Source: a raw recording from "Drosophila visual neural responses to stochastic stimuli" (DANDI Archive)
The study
The authors alter ion channel expression in single cell types of the fly's motion-detection circuit, to ask how the timing of excitatory and inhibitory inputs relates to the speed tuning of the direction-selective T4 and T5 cells. Mi1 is a medulla neuron that excites T4.

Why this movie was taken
It is one of many recordings of Mi1 collected in control and manipulated flies to measure visual responses. This one is a control: a living female with no manipulation listed (Mi1_GC6f). Mi1 neurons in the optic lobe express GCaMP6f (brighter when calcium rises), imaged by two-photon microscopy at 930 nm. There is one grey fluorescence panel. The session used visual stimuli, but what was shown during this clip, and when, is not stored. Horizontal stripes or uniform flicker are probably stray stimulus light. The clip is an excerpt (raw frames 9413-10192 of 11577), with 4 raw frames averaged per frame, so about 0.31 s per frame and 59.69 s in all, assuming 13 Hz (a series header says 3 Hz, taken to be an error). Stored frames appear already motion-corrected, which can leave black margins and jumps; smoothing is 1 px, contrast is fixed and bleaching is uncorrected. Scale is not recorded; the view may be rotated or mirrored.

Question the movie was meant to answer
How does calcium in unmanipulated Mi1 neurons vary over time during a session with visual stimuli?

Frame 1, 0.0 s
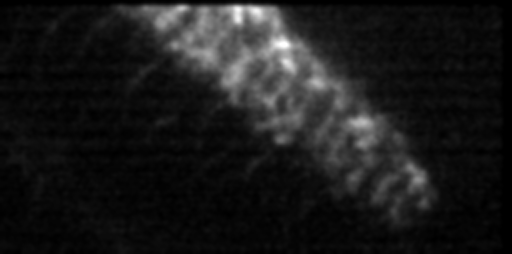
Mi1 neurons repeat across the fly's medulla, one per visual column, so neighbouring cells sample neighbouring points in space. In other work, each receives light information mainly through L1, whose glutamate inhibits Mi1. When light increases, L1 hyperpolarizes and releases less glutamate, so Mi1 depolarizes, calcium enters, and its cholinergic terminals excite T4 dendrites in the deepest medulla layer. T4 compares this input with differently timed excitation and inhibition to compute motion direction, so the time course of Mi1 signals matters. This unmanipulated fly provides the reference against which altered channel expression can be judged.

Here GCaMP6f marks a dense oblique band of Mi1 processes, probably the arbors of many columns packed within one medulla layer. Its lacy gaps are presumably unlabelled partner neurites and glia, and the faint thin fibres along one side are probably neurites linking this layer to other arbors or to cell bodies; which layer this is cannot be settled from the frame. The arbors carry clear signal along the whole band, with a few much brighter patches near one edge. Those patches could be more active or merely thicker or more strongly expressing, because one frame averaging about 0.31 s gives no baseline. Only changes over time will separate calcium from anatomy.

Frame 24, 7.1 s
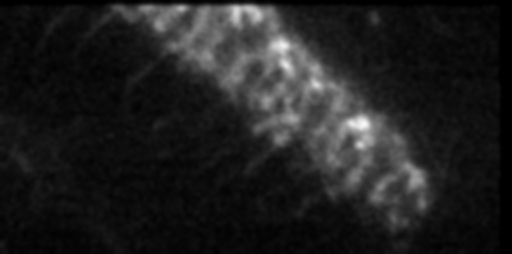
Calcium in Mi1 columns toward the tapering end probably rises here, while columns at the thick end lose signal for a time. Stray-light stripes are present at first and gone by 2.5 s. The outer ring brightens at about that moment, and the patch beside it climbs from 3.4 s, is clearly brighter by 4.9 s and ends about half above its starting level. Thick-end arbors and the fibre-side middle do the opposite, dipping by about a quarter to a third at 4 s and recovering only partly. Background light keeps a similar average without the stripes but varies more from frame to frame, so their loss probably marks a change in the stimulus pattern, not darkness. L1 may therefore be releasing its inhibition over some columns and not others.

A small shift in imaging depth could contribute: the tissue is slightly displaced as the stripes vanish, neurites beside the band change in clarity, and a faint spot appears outside it late on. The brightest patches stay in the same places, so much of their standing contrast is probably anatomy or expression. Still, opposite changes at the two ends with the lacework largely preserved fit column-specific calcium better than a change of plane.

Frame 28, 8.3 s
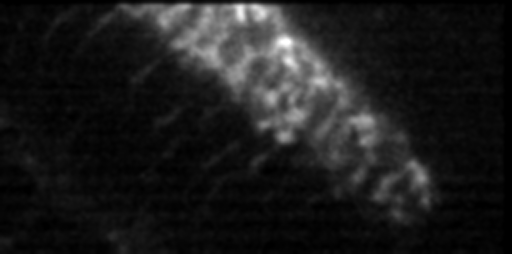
Calcium in the Mi1 arbors toward the tapering end probably falls back here, just as the stray-light stripes return at 7.4 s. The patch there is still strong at 7.4 s, then drops by more than a third by 8.3 s, and the ring and the finer arbors between them fade too. Arbors in the middle hold, and the thick end and fibre-side middle begin to brighten. The reversal is therefore regional and opposite at the two ends, as it was when the stripes vanished. If it is calcium, the tapering columns may be repolarizing as L1 or GABAergic feedback inhibits them, while pumps and exchangers clear calcium, and the thick-end columns may be released from inhibition. A decline over about a second is slow enough for GCaMP6f to follow.

Tissue movement in depth remains possible. By 8.3 s several thin neurites beside the band have come into view and the faint spot on the other side has almost vanished, so a slight tilt may add to the change. A tilt triggered by the stimulus could also keep this timing, so timing alone does not settle the cause.

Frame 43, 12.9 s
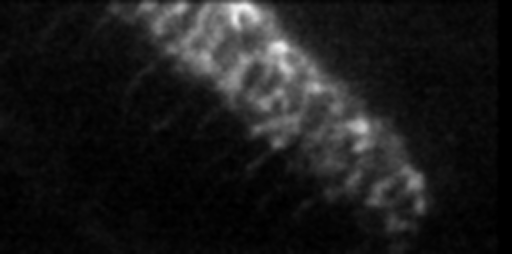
Calcium in the Mi1 columns of the thick end and fibre-side middle probably rises as a transient here. Their arbors brighten within about a second and a half of the stripes' return, peak near 8.9 s about 25 to 45% above their level at 8.3 s, and decay over the next three seconds while the stripes continue. A fast peak followed by a lower plateau is what Mi1 axon terminals show to a light step in other work, where GABAergic feedback from C2 limits the response (PMC13211874). Columns toward the tapering end do the opposite: patch and ring stay low from about 10 to 12 s.

The stripes are gone by 12.6 s, and the patch and ring have regained only a little signal by 12.9 s, so a return of calcium there is only beginning. The stripes have lasted about five seconds, like the stripe-free period before them, which suggests regularly alternating stimulus periods. Thin neurites change in clarity meanwhile, and the tissue is visibly displaced in the final frame. Movement therefore seems to follow the stimulus too and remains a competitor, although the thick-end rise decays slowly while its lacework keeps its form.

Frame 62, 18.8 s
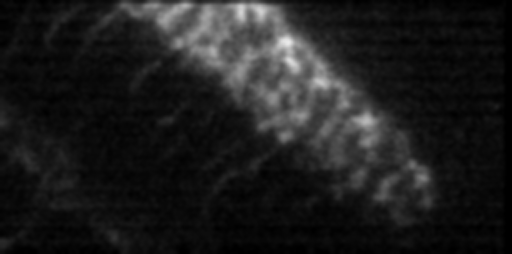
Calcium in Mi1 columns from the bright patch to the tapering end probably rises again here and stays raised for about three seconds. The patch is roughly 40% brighter by 13.8 s and remains mostly high through 16.6 s, and the ring is brighter from 14.2 to 17.5 s, both in the period without stray-light stripes. Thick-end arbors stay near their lower level meanwhile. The tapering-end rise thus repeats the response seen after the stripes first vanished, as if these columns are depolarized by one kind of stimulus, probably through lifted L1 inhibition, more than by the other.

The stripes return at about 17.5 to 17.8 s, and the pattern reverses. The ring loses about a third of its signal by 18.8 s and the patch weakens, while thick-end arbors begin to brighten. Long thin neurites also sharpen beside the band and faint diffuse processes appear across the dark gap, so the plane probably shifts somewhat here. Those processes may be another Mi1 arbor layer or the cell-body region, with the neurites probably crossing between, but no fibre can be traced all the way. Tilt may add to the change, although it repeats the earlier stimulus-linked pattern.

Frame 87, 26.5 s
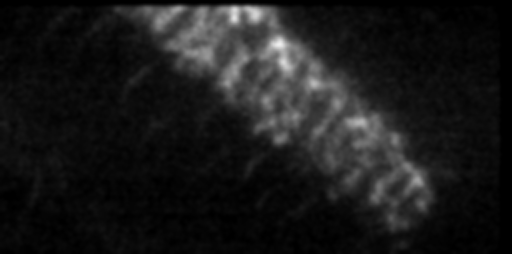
Mi1 columns at the two ends of the layer again change in opposite directions, and reverse when the stripes vanish. Thick-end arbors continue to brighten, reach about 20% above their 18.8 s level by 20.0 s and stay high through 22.2 s, while the patch and ring are low and the ring reaches its weakest at 22.2 s. The stripes are gone by about 22.8 s. By 23.4 s the thick end has dropped back, and by 23.1 s the ring and the patch have both recovered strongly; the ring is about twice its low by 25.2 s. This fits calcium favouring one set of columns under the striped light and another without it, perhaps because they view different parts of the stimulus or weigh centre and surround differently.

Tissue movement contributes more here than at the earlier switches. The faint processes across the dark gap fade by 22.8 s, a faint spot appears beyond the tapering end, and the lacework changes form somewhat. A tilt evoked by each stimulus change could mimic part of the result. The brightest arbors near the edge away from the fibres stay bright throughout, again suggesting thick or strongly expressing processes.

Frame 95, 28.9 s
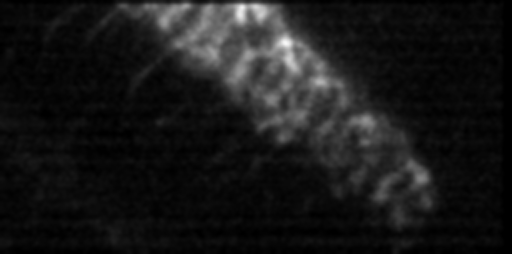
Calcium in the Mi1 columns from the bright patch to the tapering end probably falls here, after a small local rise late in the stripe-free period. The patch and ring peak at about 27.1 s, are already weaker when the stripes return at 27.7 s, then drop steeply from 28.6 s. By 28.9 s the patch is about 40% below its peak and the finer arbors around it have faded too. Returning L1 or GABAergic inhibition could hyperpolarize this group of columns and close their calcium channels, and a drop over about a second suits GCaMP6f. This is the third return of the stripes to be followed by such a fall.

Thick-end arbors largely keep their signal but, unlike after the two earlier returns, do not brighten. Tilt could contribute, because neurites beside the thick end sharpen while those near the middle and tapering end fade. The background does not become darker or brighter on average when the stripes return; its fluctuations change form. A fall therefore need not mean that these columns see simple darkening, only that the new pattern drives them less.

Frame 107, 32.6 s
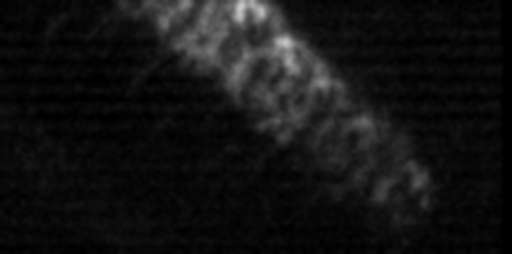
Mi1 signal falls along nearly the whole layer by the end of this interval, to about a quarter below its level at 28.9 s. Patch, ring and the arbors between them sink first and steadily. The thick end stays bright until about 31.4 s, then loses about a quarter by 32.6 s. If this is calcium, the tapering columns are still being held down, and the others join late as L1 or GABAergic inhibition of many columns increases, which would lower acetylcholine release onto T4.

Tissue movement remains at least as likely for the layer-wide part. The lacework briefly changes form between 30.2 and 30.8 s, neurites beside the middle appear at 30.8 s, and parallel processes emerge nearer the tapering end, so the plane is changing. By 32.6 s most neurites have faded and the arbors are softer, as expected if the layer leaves focus. The stripes persist throughout, so this slow fall does not begin with a new change of light; low signal at the tapering end is the usual state under them, but the loss at the thick end is new.

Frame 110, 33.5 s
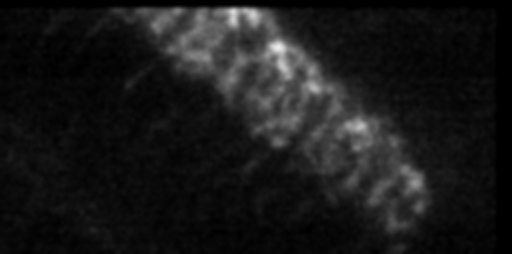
Mi1 signal recovers within about a second from the middle of the layer to the tapering end, but hardly at the thick end, so only part of the preceding widespread dimming is reversed. At 32.9 s the tissue shifts and the outermost arbors become a more distinct ring, which may be that region returning to focus. Between 33.2 and 33.5 s the patch and ring brighten strongly; by 33.5 s the patch is about twice its level at 32.6 s and the arbors at the edge away from the fibres have recovered too. Fibre-side arbors near the thick end stay low.

The second step is the better candidate for calcium entry, perhaps as L1 inhibition lifts over these columns. The stray-light stripes are gone by 32.9 s, just before it, and the tapering end has now brightened after every loss of the stripes. Average background light does not drop with them, so the rise needs no response to darkness; the columns are probably driven better by the new pattern. Finer lacework sharpens too, so focus may still contribute.

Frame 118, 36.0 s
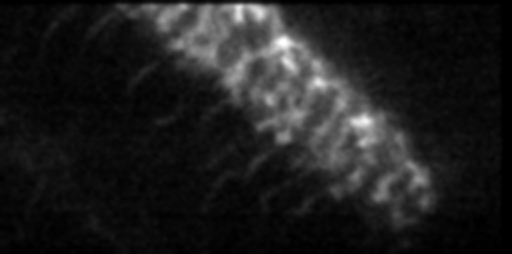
Mi1 columns toward the tapering end keep most of their recovered signal in this stripe-free interval, while thick-end columns stay low until the last 0.3 s. The patch strengthens to about 34.2 s and then dims slightly by 35.7 s, and thick-end arbors vary little at about a quarter below their earlier level. By 36.0 s nearly the whole layer brightens together, by a quarter to two fifths, including the outer ring. If this is calcium, many columns may be depolarizing as L1 releases less glutamate, and GCaMP6f can rise this quickly. No change in the stray-light stripes accompanies the step.

The tissue also shifts at 35.7 s, and by 36.0 s a row of curved, roughly parallel neurites stands out beside the middle and tapering end. Calcium entering the neurites themselves might reveal them, but a plane that now cuts along them is likelier, so focus probably contributes to this shared step. Their regular spacing suggests neurites of successive columns, probably Mi1 axons linking arbor layers.

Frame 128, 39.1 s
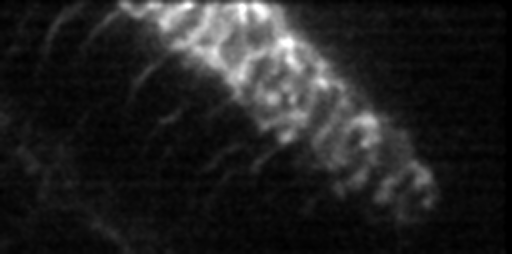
Calcium probably rises in Mi1 columns from the thick end to the fibre-side middle and falls at the tapering end during the last second. The preceding shared brightening partly retreated by 36.3 s; thick-end arbors then drifted upward from about 37 s. Stray-light stripes return at about 38 s. At 38.5 s the thick-end arbors jump by almost a third, and by 39.1 s they are stronger still with much the same outline, while the patch and ring have lost a fifth to a quarter since 38.5 s. Lifting of L1 inhibition over the thick-end columns would depolarize them and open calcium channels. This is the third return of the stripes to be followed by a thick-end rise, after those near 7.4 and 17.5 s, although the one at 27.7 s was not.

Focus still competes. Neurites beside the thick end and the faint processes across the gap become clearer with the rise, while neurites near the tapering end fade, as tilt would produce. Calcium spreading through whole Mi1 cells could explain the first two together with the opposite change in other columns, and the arbors' pattern is well preserved, so calcium is the better reading here.

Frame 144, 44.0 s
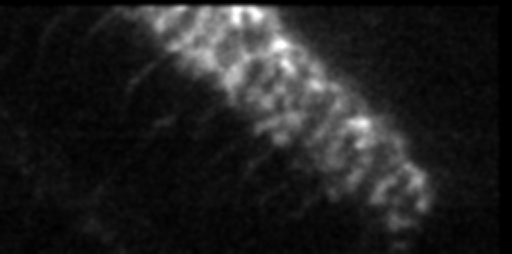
Calcium in the thick-end Mi1 columns probably stays raised through the striped light here, easing only slightly. Their arbors hold until about 40.0 s, step down by about a tenth by 40.6 s, and are then nearly level through 43.4 s. A small early decline to a plateau would fit adaptation or feedback inhibition while the drive continues. Patch and ring near the tapering end are lower over the same period, with the patch weakest at 43.1 s.

The stripes fade by about 43.1 s and the two ends exchange again. By 43.7 s the patch has brightened by about half and the ring by about a third from their values at 43.4 s, and both are still high at 44.0 s, while the thick end slips a little. L1 disinhibition of the tapering columns would fit, and the timing matches every earlier loss of the stripes. The tissue is displaced in the last frame, small processes appear just beyond the tapering end, and the faint processes across the gap nearly vanish, so tilt may add to the change. The lacework at that end keeps its form closely, however, which favours calcium as the main cause.

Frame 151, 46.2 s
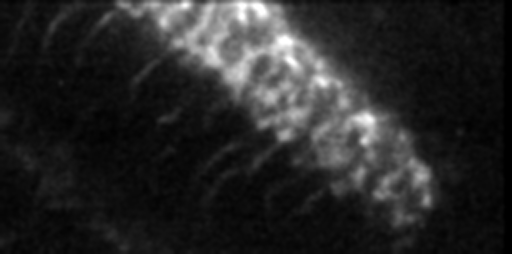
Mi1 signal rises gradually along most of the layer in this stripe-free interval, after a slight dip at 44.6 to 44.9 s. Arbors from the thick end through the middle strengthen from 45.2 s and are brightest at 46.2 s. The patch near the tapering end keeps the high level it reached at the last loss of the stripes and adds to it from 45.5 s, and the ring gains about a tenth. The recovery of the tapering columns is therefore sustained, and this time the thick end joins it instead of falling further.

If this is calcium, L1 inhibition may be lifting over many columns, and depolarization spreading along each Mi1 cell could brighten its neurite too. Neurites do emerge beside both the thick and tapering regions, and the faint processes across the gap return, so the opposing end-to-end changes of a simple tilt are less evident. New curved neurites and a small displacement mean that a shift of the whole plane could still contribute. No change in the stripes marks the start of this slower rise, so it cannot be tied to a stimulus switch.

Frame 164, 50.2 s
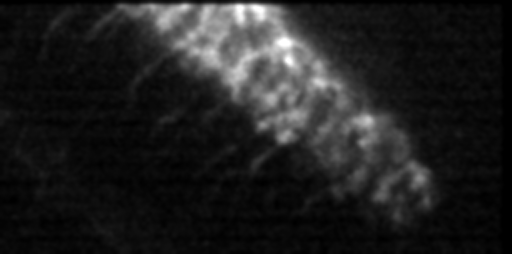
Mi1 signal peaks along the whole layer between 46.5 and 47.7 s, its highest so far, and then calcium probably falls in the columns from the bright patch to the tapering end. Patch and ring are strongest at about 46.8 s. Stray-light stripes return at about 48 s; the ring loses about a third of its signal from 47.7 to 49.2 s, and the patch and the fine arbors between them are also much weaker by then. Arbors from the thick end to the middle lose much less, about an eighth at the thick end by 50.2 s, but they do not rise as they did after some earlier returns. The preceding high level may have left them little room to increase.

The patch and ring keep their shape closely as they dim, and the tissue is hardly displaced at this switch, which favours calcium. Every return of the stripes so far has been followed by weakening at this end, and every loss by recovery, so a stimulus link is now well supported. L1, GABAergic feedback or an antagonistic surround could lower calcium here. Neurites beside that end also fade, so some stimulus-evoked movement remains possible.

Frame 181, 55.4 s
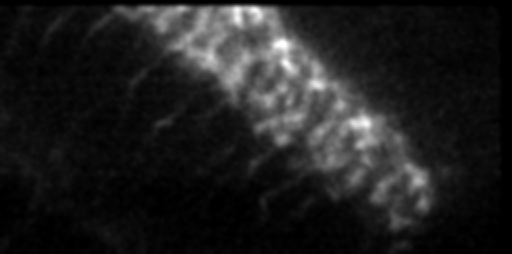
Mi1 columns from the bright patch to the tapering end stay at low signal while the stripes last, then recover in steps. The patch is lowest from 51.7 to 52.6 s. The stripes are gone by about 53.2 s; patch and ring rise by 53.5 s, slip back at 54.2 and 54.8 s, and then brighten strongly together with the fine arbors between them by 55.4 s. Fibre-side arbors from the thick end to the middle decline meanwhile, reaching their lowest at 53.8 s, and recover only a little by 55.4 s.

This is another recovery following the stripes' loss, with the opposite trend at the thick end, so the tapering columns are probably again driven better by the stripe-free light. L1 inhibition would lift over them and calcium would enter. The first step comes within about half a second, and the uneven rise after it may follow fluctuations of the stimulus. The tissue is hardly displaced at this switch and the ring and patch keep their form, so calcium is favoured. A hooked neurite and a faint spot beyond the tip appear by 55.4 s, however, so focus may add to the final step.

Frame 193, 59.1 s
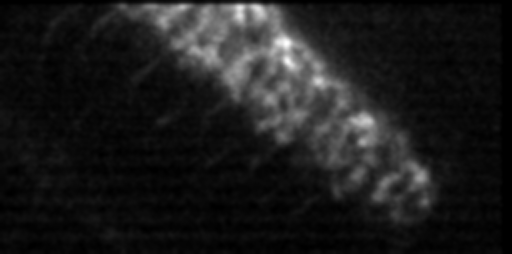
Calcium in Mi1 columns from the bright patch to the tapering end probably stays raised for about three seconds and then falls as the stripes return. The patch remains high through 58.5 s, apart from small fluctuations. Stray-light stripes reappear at about 58.2 to 58.5 s, and by 59.1 s the patch has lost about a fifth of its signal, the finer arbors around it have dimmed with their outlines largely kept, and the outer ring is weaker too although still distinct. L1 may again be inhibiting these columns, or GABAergic feedback or an antagonistic surround may be acting.

Thick-end arbors follow a different course. They peak near 56.6 s and decline by about a fifth before 58.8 s, mostly without stripes, then stop falling. This again fits columns at the two ends responding differently to the same alternation. Neurites beside the middle and tapering end fade from 58.5 s. Falling calcium throughout Mi1 cells could do this, but a small depth shift, perhaps fly movement evoked by the stimulus, could contribute.

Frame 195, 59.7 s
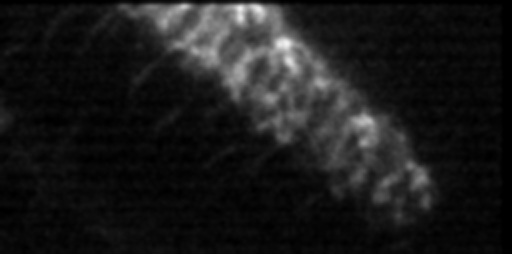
Mi1 signal keeps falling from the bright patch to the tapering end after the stripes' return. The outer ring dims at 59.4 s and looks broken up by 59.7 s, and the patch and the finer arbors between the two weaken by about a tenth, while arbors at the thick end hold. The tapering end is again losing signal as a group with the thick end spared, as after the earlier returns of the stripes. Renewed L1 inhibition, GABAergic feedback or an antagonistic surround could lower calcium in these columns.

Tilt may add to the final change. A curved neurite beside the thick end becomes longer and clearer as the ring fades, and a faint spot appears far across the gap, so the neurites' changes cannot be read as calcium alone. The clip ends with a consistent link between the stripes and opposite calcium changes at the two ends. Which stimulus feature drives each end, and how much stimulus-evoked movement adds, stays unknown.

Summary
Mi1 neurons repeat column by column across the medulla. In other work, light reduces L1's glutamate release, so Mi1 depolarizes, calcium enters, and acetylcholine release excites T4. GCaMP6f here marks a layer of Mi1 arbors whose brightest patches stay in place from 0.0 to 59.7 s, so much of their contrast is probably anatomy or expression. On top of this, signal follows the stray-light stripes, which alternate about every 5 s (present to 2.3, 7.4 to 12.5, 17.5 to 22.6, 27.7 to 32.7, 38 to 43, 48 to 53 s and from 58.2 s). The tapering end brightens after each loss of the stripes and dims after each return. The thick end often does the opposite, most clearly rising after the returns near 7.4, 17.5 and 38 s. A slower swing lies beneath: the layer sinks to its lowest at 32.6 s, more than doubles to a peak at 46.5 to 47.7 s, and ends near its starting level. Tissue movement accompanies some changes, most evidently near 18, 22 and 30 to 33 s.

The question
The movie answers it in part. Mi1 calcium probably changes with the alternating stimulus, over about half a second to two seconds, and in opposite directions at the two ends of the layer. The sign at the tapering end is the same at all 11 switches with enough frames on both sides, and its lacework is nearly as well preserved across most switches as between them, which favours calcium over focus. Average background light is similar with and without stripes; without them it fluctuates more from frame to frame. The columns are therefore probably distinguishing stimulus patterns, not simply light from dark. Early switches also displace the tissue, but the tapering end still changes near 48 and 53 s with little displacement. Without the stimulus record or a calcium-independent marker, the driving feature and true amplitude remain unknown.

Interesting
First, the two ends respond oppositely to one alternation. Their columns may view different parts of the stimulus or weigh centre and surround differently; GABAergic feedback from C2, which limits Mi1 responses in other work (PMC13211874), could help. Confidence in a neural contribution is moderate to high, in the mechanism low. Logged stimuli, receptive-field mapping and tdTomato would test it.

Second, curved, roughly parallel neurites leave the layer at fairly regular intervals (36.0 and 46.2 s). They are probably Mi1 axons of successive columns, linking this layer to the faint processes across the gap; other control flies show such axons joining two arbor layers. Confidence is moderate to high; a z-stack with sparse Mi1 labelling would trace them.

Third, the arbors surround rounded dark spaces, clearest at 46.2 s and in the ring at the tapering end. These could hold unlabelled columnar partners or glia, making each ring roughly one column's outline. Confidence is low to moderate; co-labelling L1, T4 and glia would test it.

